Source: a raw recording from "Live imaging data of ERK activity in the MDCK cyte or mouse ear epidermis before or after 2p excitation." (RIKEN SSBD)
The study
The authors use 2paRAF, a two-photon-activated RAF1 switch (CRY2 fused to mTagBFP2) in which light recruits RAF1 to the plasma membrane, upstream of ERK. ERK activity is imaged in MDCK cysts, mouse organoids and the ear epidermis of living mice, with or without the phorbol ester TPA.

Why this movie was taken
It is the baseline for the TPA-treated skin; recordings after photoactivation of a strip, with and without TPA, are separate files. No photoactivation is given here. It shows the basal layer of the ear epidermis of a living mouse expressing 2paRAF and a nuclear ERK FRET sensor (EKAREV-nls, inferred), treated twice with TPA (dose and timing unknown). Two-photon imaging at 880 nm, one plane, 20 frames 2 min apart (0 to 38 min), each panel 339 µm wide. Left: sensor brightness (CFP + FRET). Right: FRET/CFP ratio as hue, from blue (0.66 or less) through cyan, green (0.90) and yellow to red (1.14 or more; higher means more ERK activity); saturated pixels are grey. Channel identity is inferred. Hue near large bright round structures (probably hair follicles) is unreliable. Images are smoothed, not registered.

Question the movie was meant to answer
How is ERK activity distributed across TPA-treated basal epidermis before photoactivation, and does it change over time?

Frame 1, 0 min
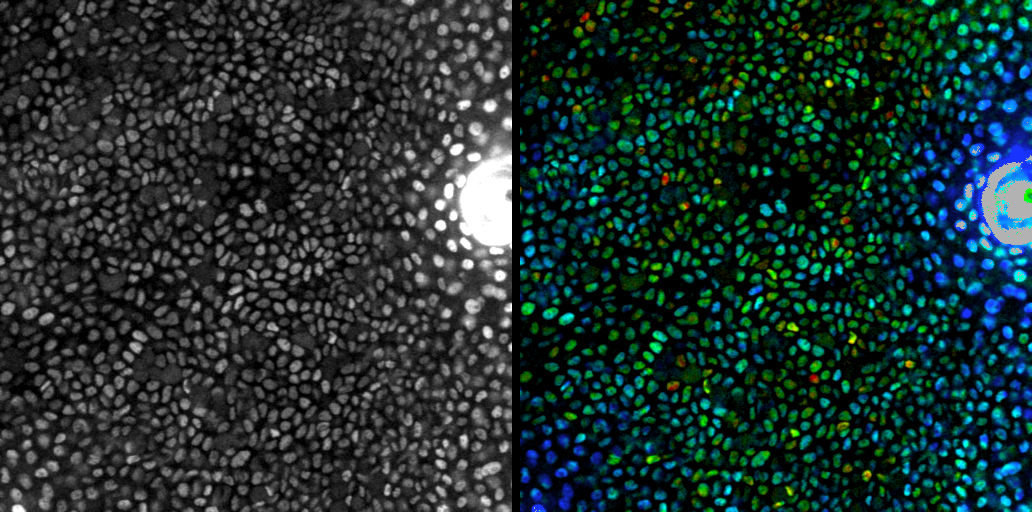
The basal layer of the ear epidermis is a tightly packed sheet of keratinocytes that divide to renew the skin and send daughters upward to differentiate. In these cells, growth factor receptors signal through RAS, RAF and MEK to ERK, which promotes proliferation. The nuclear FRET sensor reports the balance between ERK and opposing phosphatases. TPA activates protein kinase C, which in other work feeds into RAS-RAF signalling and promotes release of EGFR ligands; repeated doses cause epidermal thickening. In mouse skin, ERK activity can also spread between neighbours in radial bursts. Here 2paRAF is present but not deliberately activated, so the movie asks what the TPA-primed tissue does on its own.

At the start, ERK activity is intermediate in most keratinocytes but varies from cell to cell. A few scattered nuclei have high ratios beside moderate neighbours, and no radial patch of active cells stands out. Some high-ratio nuclei are dim, so noise or a different cell type could contribute. Ratios are lower around the probable hair follicle, where glare makes them unreliable, and in one far corner. Nuclei in both places are larger and rounder, so the plane probably cuts suprabasal cells there. One frame cannot separate steady differences from brief pulses.

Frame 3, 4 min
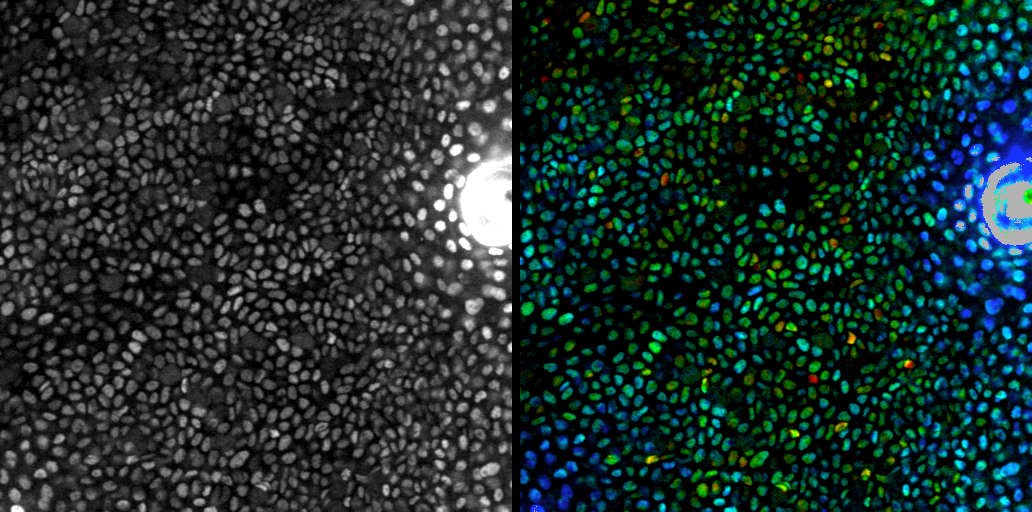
ERK activity holds steady across the sheet over these 4 min: most keratinocytes stay at intermediate ratios, and no group of neighbours rises together or passes activity outward. What the interval adds is persistence in some of the scattered high cells. One elongated nucleus in the follicle-distant half and another near the middle of the lower field stay high in all three frames while the cells around them remain moderate. These look like sustained cell-to-cell differences rather than pulses of a minute or two, perhaps from differing receptor or RAF input, phosphatase level or cell-cycle state. A different cell type or an optical artefact remains possible.

Other cells are less constant: a small, high-ratio nucleus near the first drops toward its neighbours by 2 min. Its small size makes noise or a slight focal shift as plausible as ERK switching off. The low-ratio zones by the follicle and in the far corner also persist, consistent with depth or glare.

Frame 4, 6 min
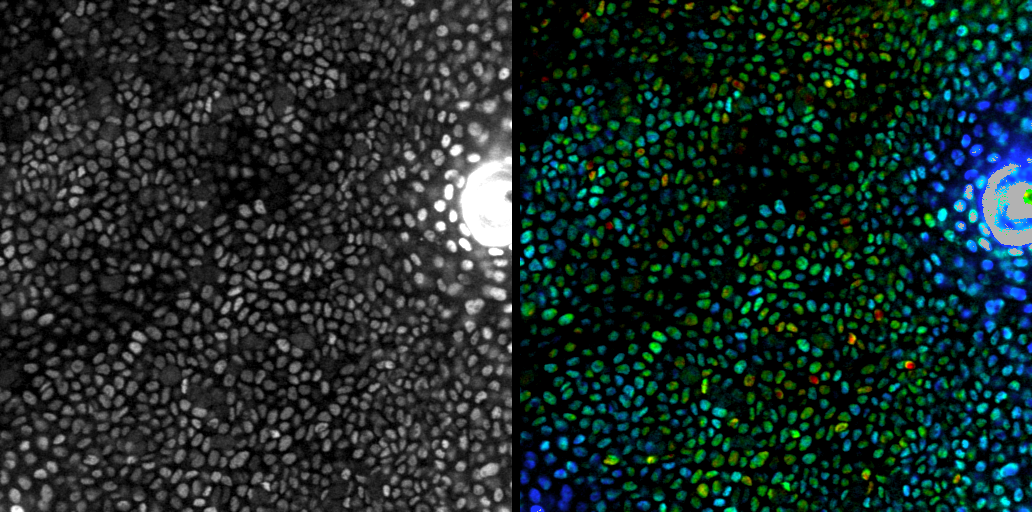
ERK activity keeps the same uneven distribution across the sheet, with most keratinocytes still at intermediate ratios. The small changes occur in single cells and go both ways. In the follicle-distant half, a small nucleus that was already raised climbs further, and two adjacent nuclei also rise, while the cells around them stay moderate. Elsewhere, a high nucleus near the mid-field falls toward its neighbours. Opposite changes in scattered cells argue against a sheet-wide shift in TPA-driven signalling. The adjacent pair could share a local ligand source, but no surrounding ring of cells follows, so this is not a radial burst.

The elongated high nucleus noted earlier and several in the lower field remain high through 6 min, which strengthens the case for sustained differences between cells. The risers and fallers are mostly small or dim nuclei, and one frame's change cannot distinguish brief ERK fluctuations from noise or a slight focal shift.

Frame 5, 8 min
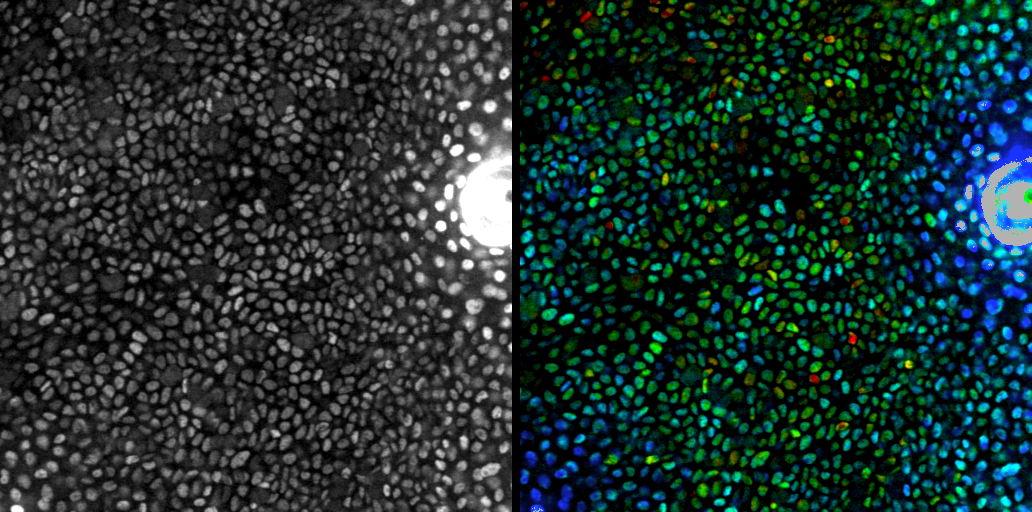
ERK activity still shows no coordinated rise or outward spread. Most keratinocytes keep intermediate ratios, and the changes remain cell by cell. Between the mid-field and the follicle, one high nucleus becomes more so while its neighbours barely move. In the lower field, one nucleus that was high at 6 min drops to a moderately raised ratio, another fades, and a third climbs. The long-lived high cell in the lower field stays high, while the elongated nucleus in the follicle-distant half slips to a moderately raised ratio. Sustained differences therefore coexist with less stable readings, which could be brief ERK fluctuations or noise in small nuclei.

In the follicle-distant half, one large, well-defined nucleus loses its sharp edge and its sensor spreads into a dimmer, wider patch. That is how a nuclear sensor would look when the nuclear envelope breaks down as a cell enters mitosis.

The low-ratio zone in the far corner now includes more cells as the whole sheet becomes brighter, so the plane has probably shifted slightly. This need not mean that ERK switched off in basal cells; it supports the earlier depth explanation.

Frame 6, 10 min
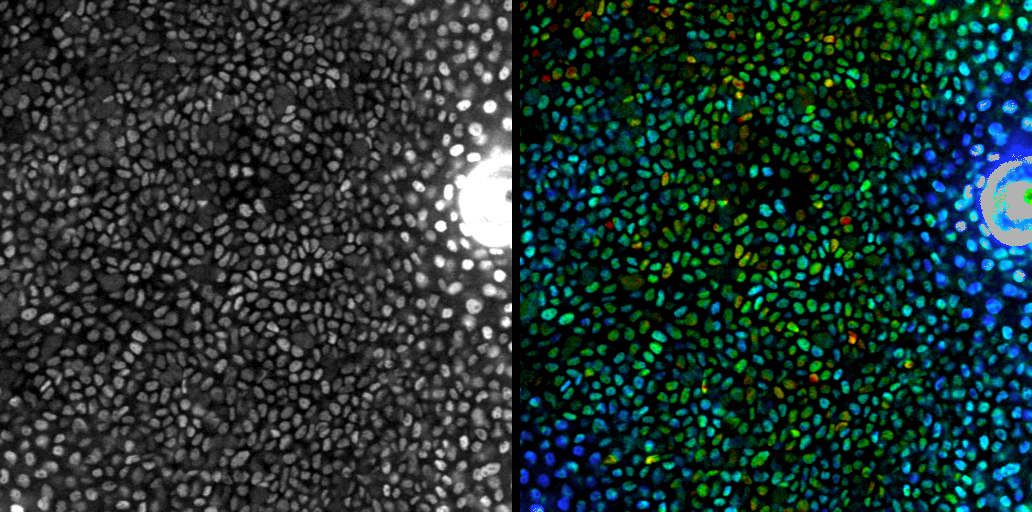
ERK activity remains a cell-by-cell mosaic, with no group of neighbours rising together. The nucleus between the mid-field and the follicle that climbed at 8 min is still high and now reads high across more of its area, while the cells touching it stay intermediate. A reading that lasts into a second frame is harder to blame on noise, so this cell may be holding raised ERK activity without detectably activating its neighbours. A moderately raised cell nearer the upper edge is also stable.

In the lower field, the two most active nuclei slip slightly but stay above their surroundings, and the elongated nucleus in the follicle-distant half also remains raised. Their high state is therefore persistent but not fixed, although a small focal change could alter such readings too. The far-corner cells keep low ratios. Nuclei beside the follicle contain more saturated pixels, so their ratios say little about ERK there.

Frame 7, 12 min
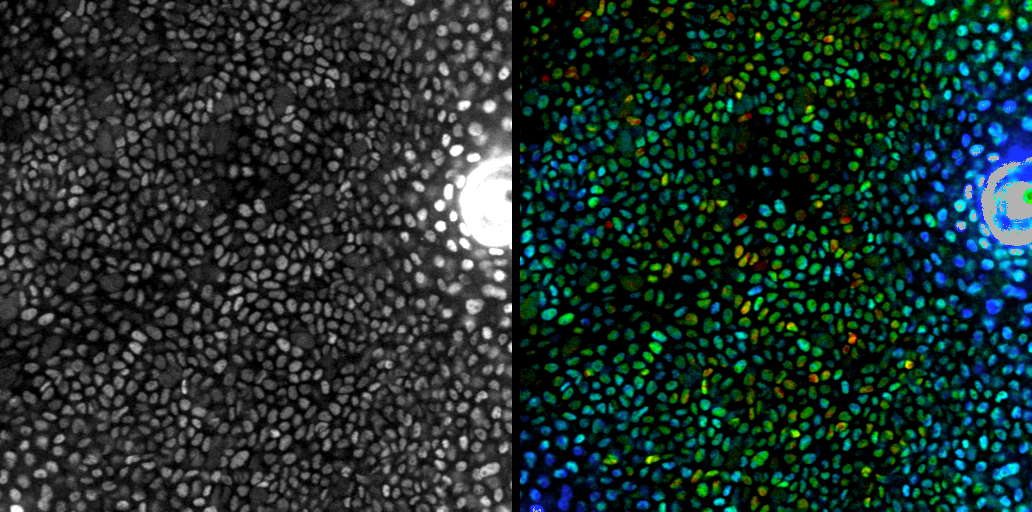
ERK activity stays a mosaic, now with a small concentration of raised readings near mid-field: several nuclei sit at high ratios, and one dim nucleus beside them climbs. They do not form an expanding ring, and the rising members are dim, so noise could inflate their ratios. The high nucleus between mid-field and follicle stays high for a third frame but over a smaller area, with moderate neighbours, which supports sustained, cell-confined activity.

The far corner reads slightly higher, while the whole sheet dims and the weakly labelled patch above mid-field widens. A shift in plane probably explains both better than renewed ERK signalling.

Several dim, evenly filled bodies larger than nuclei persist among the keratinocytes, and new ones form where a nucleus stood before: toward the follicle and near mid-field, a nucleus turns diffuse between 10 and 12 min. These are probably rounded mitotic cells whose nuclear sensor disperses when the envelope breaks down, as TPA-driven proliferation would predict. Their spread signal makes their own ratios hard to read.

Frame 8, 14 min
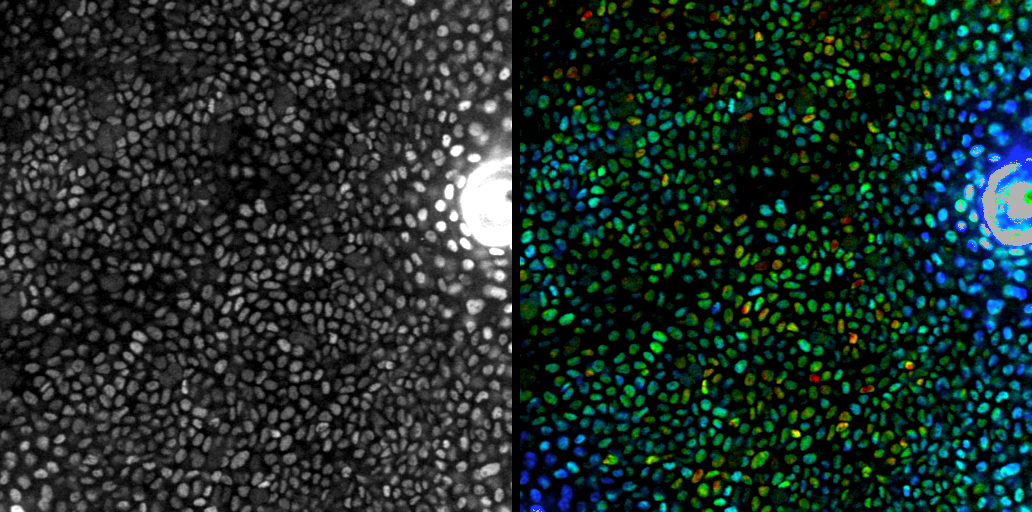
ERK activity stays a patchwork of individual cells, and the small mid-field concentration noted at 12 min does not grow into a burst. Its dim, high nucleus persists and one neighbour becomes slightly more active, but others slip back toward intermediate ratios. A ligand-driven wave should instead recruit a surrounding ring.

Between mid-field and the follicle, the long-lived high cell holds into a fourth frame over a still smaller area. Two separate nuclei nearby, already raised at 12 min, climb further, as does one in the lower field, while most cells touching them remain moderate. These cells may be amplifying their own RAF-MEK-ERK signal, perhaps in a TPA-primed state, but the small, dim nuclei still leave noise possible.

In the lower field, one of the large diffuse cells elongates, as a mitotic cell does when it starts to separate its chromosomes. Far-corner cells stay low, with no further change in ratio as the sheet dims again.

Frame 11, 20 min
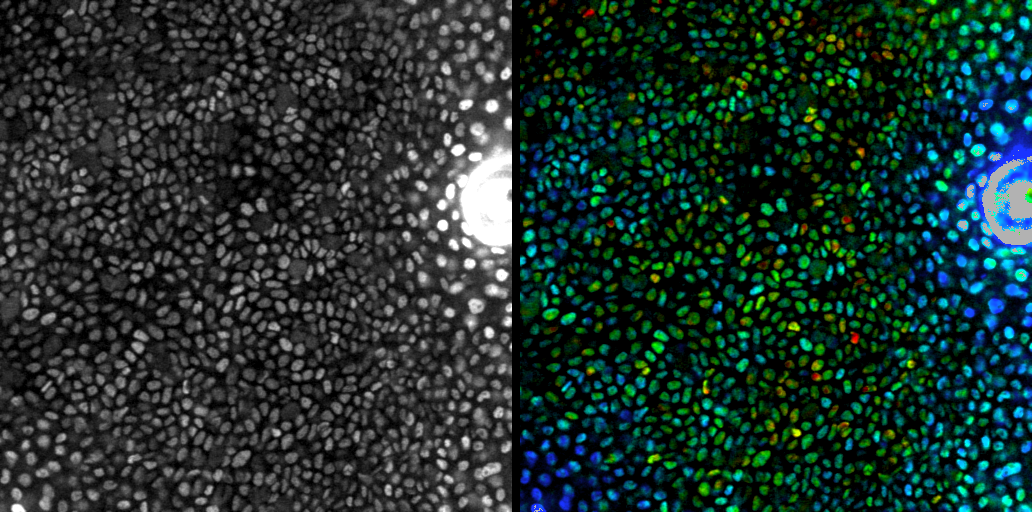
Keratinocytes are dividing in this TPA-treated sheet. In the lower field, a large diffuse cell that had elongated at 14 min shows two lobes by 16 to 18 min, as expected of two daughters. Near the long-lived high cells and elsewhere, several crisp nuclei lose their edges between 14 and 18 min and become large diffuse bodies, so those cells are entering mitosis as their nuclear envelopes open.

ERK activity still switches cell by cell. In the follicle-distant half, a small nucleus that had been very high and dipped at 14 min climbs from raised at 16 min to very high again by 20 min, while the cells around it stay low to intermediate. Repeated rises in one cell fit ERK pulses, although its small size leaves it sensitive to depth. Nearby, another nucleus peaks at 18 min and partly falls by 20 min. In the lower field, several nuclei high at 18 min drop, perhaps because phosphatases outpaced MEK input; another stays high throughout. The mid-field concentration largely loses its high readings without spreading.

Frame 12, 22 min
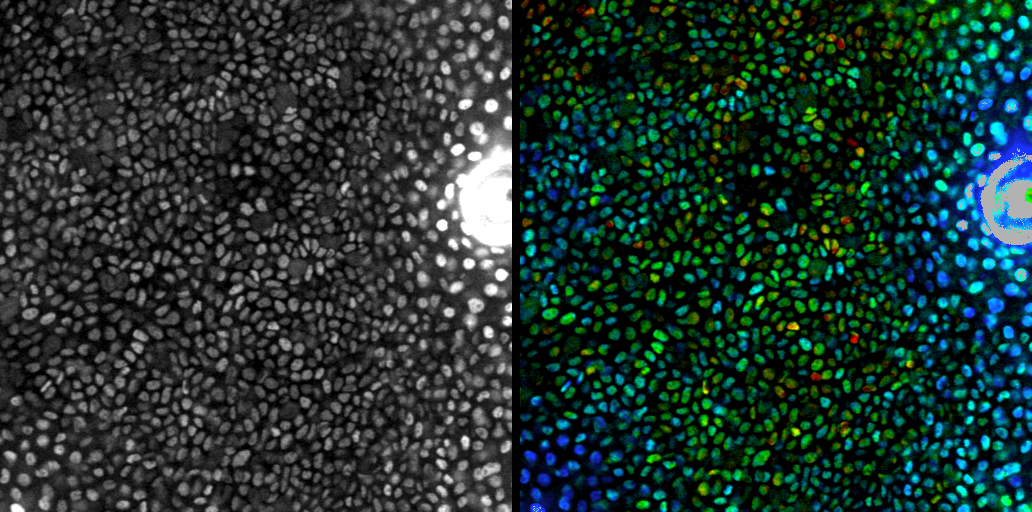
ERK activity keeps switching cell by cell. Between mid-field and the follicle, a dim nucleus that was modestly raised at 20 min becomes one of the highest. The already high cell touching it slips slightly, and their other neighbours stay intermediate. This could be RAF-MEK-ERK activation within that cell, or a ligand passed from its neighbour. One adjacent pair cannot separate the two, and low signal could exaggerate the rise. Near the upper edge, one nucleus in a loosely raised group also becomes very high.

A little lower, a very high nucleus partly falls and another dim high one fades, while one member of a small raised cluster climbs. The tissue therefore gains and loses active cells within the same 2 min, with no net shift and no expanding ring. The small nucleus in the follicle-distant half that reached a very high ratio at 20 min holds it, and the long-lived high cell in the lower field persists.

Mitosis continues: below the upper-edge group, an elongated nucleus widens and dims at 20 min and is fully diffuse by 22 min, the sign of envelope breakdown.

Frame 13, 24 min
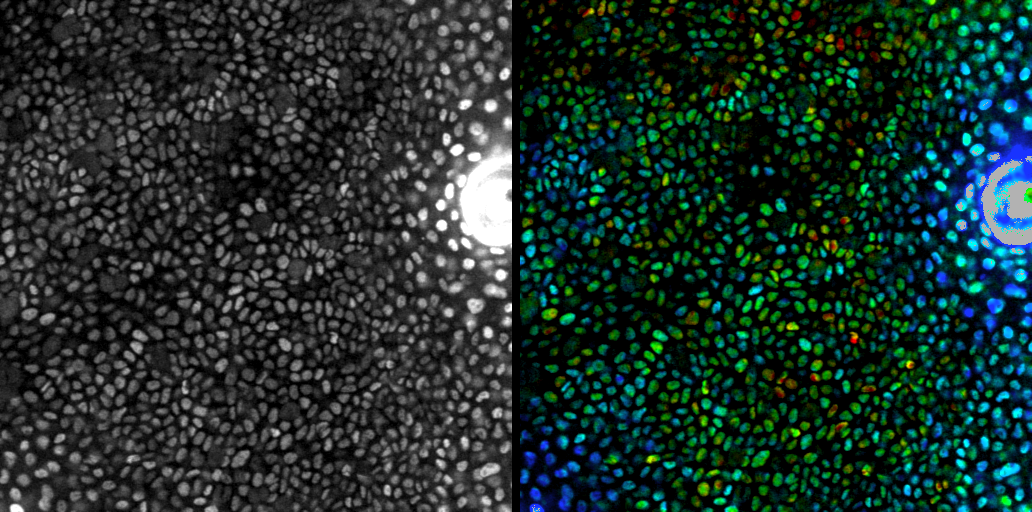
ERK activity now rises together in a neighbourhood near the upper edge. Around the nucleus that became very high at 22 min, several keratinocytes reach very high ratios, and the mean within about 15 µm climbs from 0.94 to 0.99 while cells 30 µm away barely change. Growth around a few starting cells fits the onset of a ligand-driven burst, although the nuclei are somewhat dim and no outward ring has formed yet. A few cells between mid-field and follicle also read high together.

Elsewhere, activity moves in opposite directions even in neighbours. In the follicle-distant half, two well-labelled nuclei trade places: one rises from intermediate to raised while the other falls slightly. Each cell there probably sets its own balance of RAF-MEK-ERK input and phosphatase activity, though a small depth change could mimic one swap. The small, very high nucleus nearby falls to a moderately raised ratio. In the lower field, the long-lived high cell persists.

More nuclei in the follicle-distant half turn diffuse, so cells keep entering mitosis.

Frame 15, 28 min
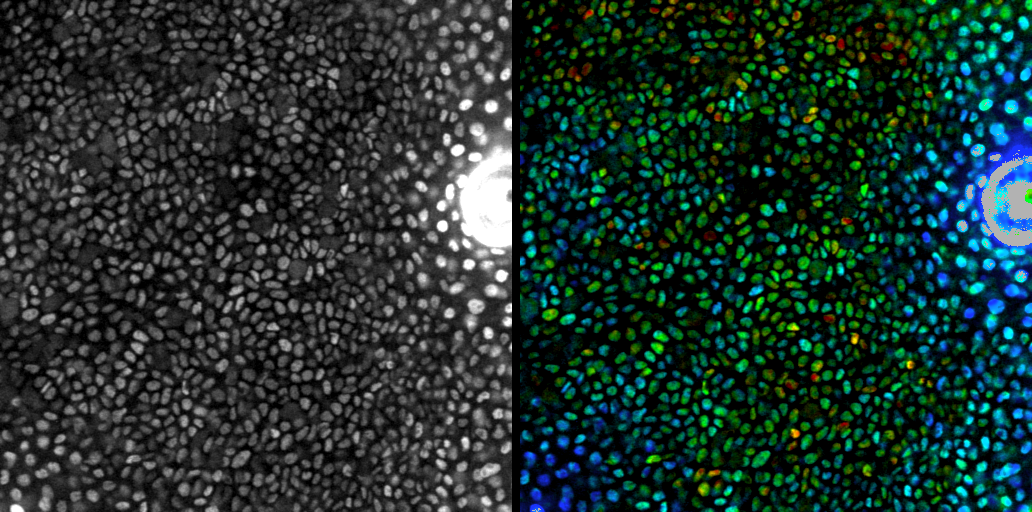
ERK activity intensifies in the group near the upper edge. From 24 to 28 min the mean ratio within about 15 µm of its centre rises from 0.99 to 1.03, and cells 15 to 30 µm away also climb, while those beyond 30 µm stay level. The group holds through a change in focus, and many neighbours share the rise, so noise in dim nuclei is a poor explanation. In other work, TPA makes such bursts more frequent through EGF receptors and their released ligands (PMC4337632); this patch is probably one, but the ligand is not seen here.

The smaller group between mid-field and the follicle does the opposite: two neighbours drop to intermediate ratios, while a third just above them stays very high at 26 and 28 min. Two touching nuclei beside a rounded, probably mitotic cell become raised, which could reflect brief local sharing or noise. In the lower field, a well-labelled nucleus is raised at 26 min and more so at 28 min, and the long-lived high cell persists. The follicle and far-corner zones stay low.

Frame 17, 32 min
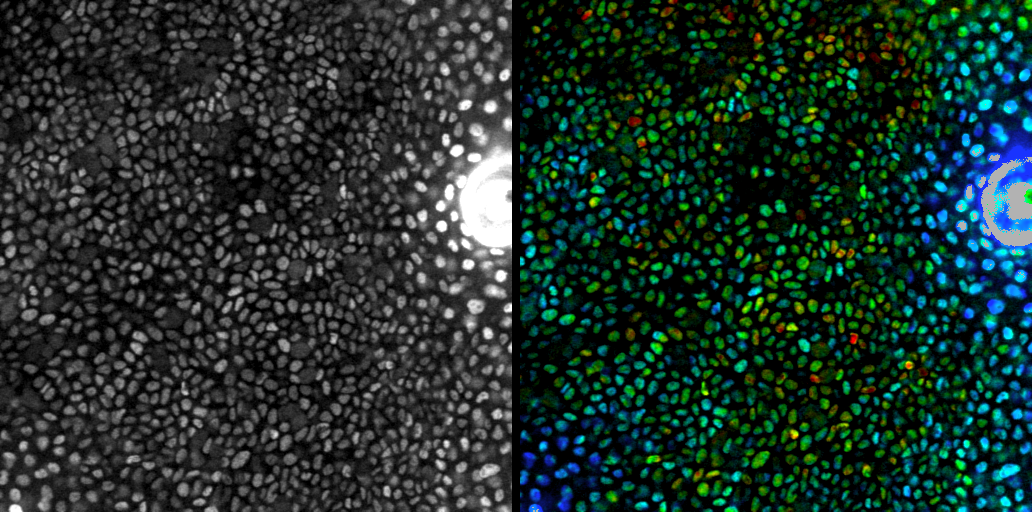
The ERK burst near the upper edge reaches its height and begins to shift outward. Its core peaks at 30 min at a mean ratio of 1.05 and eases to 1.02 by 32 min, while the ring 15 to 30 µm out goes on rising. At 30 min a few very high cells lie on its follicle side, about 35 µm from the centre. A fading core with later-rising neighbours fits cell-to-cell relay, although single-cell timing is too noisy to give a speed.

A smaller group builds beside the rounded mitotic cell between mid-field and the follicle: one member climbs by 30 min, and by 32 min three nuclei in a row read high. Short-range ligand passing or independent activation could explain this. The very high nucleus just above them falls to a moderate reading. In the follicle-distant half, two nearby nuclei reach very high ratios, within a neighbourhood that is also rising. In the lower field, one bright nucleus climbs further and another slips.

Two more lower-field nuclei turn diffuse by 30 to 32 min, one next to the reformed nuclei of the pair seen dividing earlier.

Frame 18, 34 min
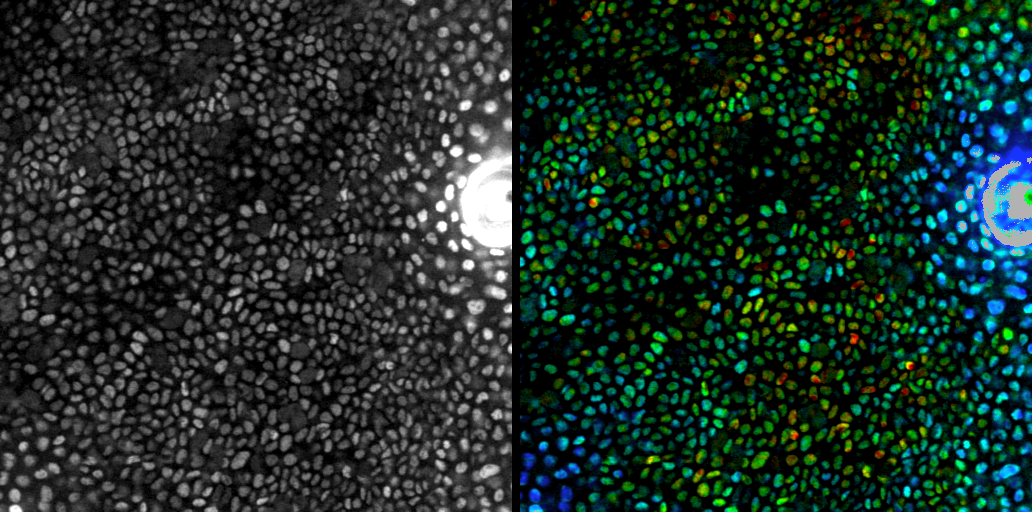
ERK activity spreads over more of the sheet. In the burst near the upper edge, cells 30 to 45 µm from the centre now rise (mean 0.91 to 0.93) while the core stays high, again suggesting outward passage. The two very high nuclei in the follicle-distant half drop back, but cells around them climb, so activity there has moved into a wider patch rather than ended. A third concentration grows in the lower field. The plane also dims at this time, which tends to raise ratios everywhere, so part of the increase may be focus.

Between mid-field and follicle, the high row stays raised and its follicle-side member climbs further. The nucleus just above, which had fallen by 32 min, returns to a very high ratio, and several small nuclei below rise while others stay intermediate. Local ligand passing and cell-autonomous pulses both fit.

The rounded cell beside this row, diffuse since 16 min, starts to show internal structure, perhaps the beginning of its division. On the lower flank of the follicle zone, a bright nucleus moves from a low to an intermediate ratio, though ratios there are less reliable.

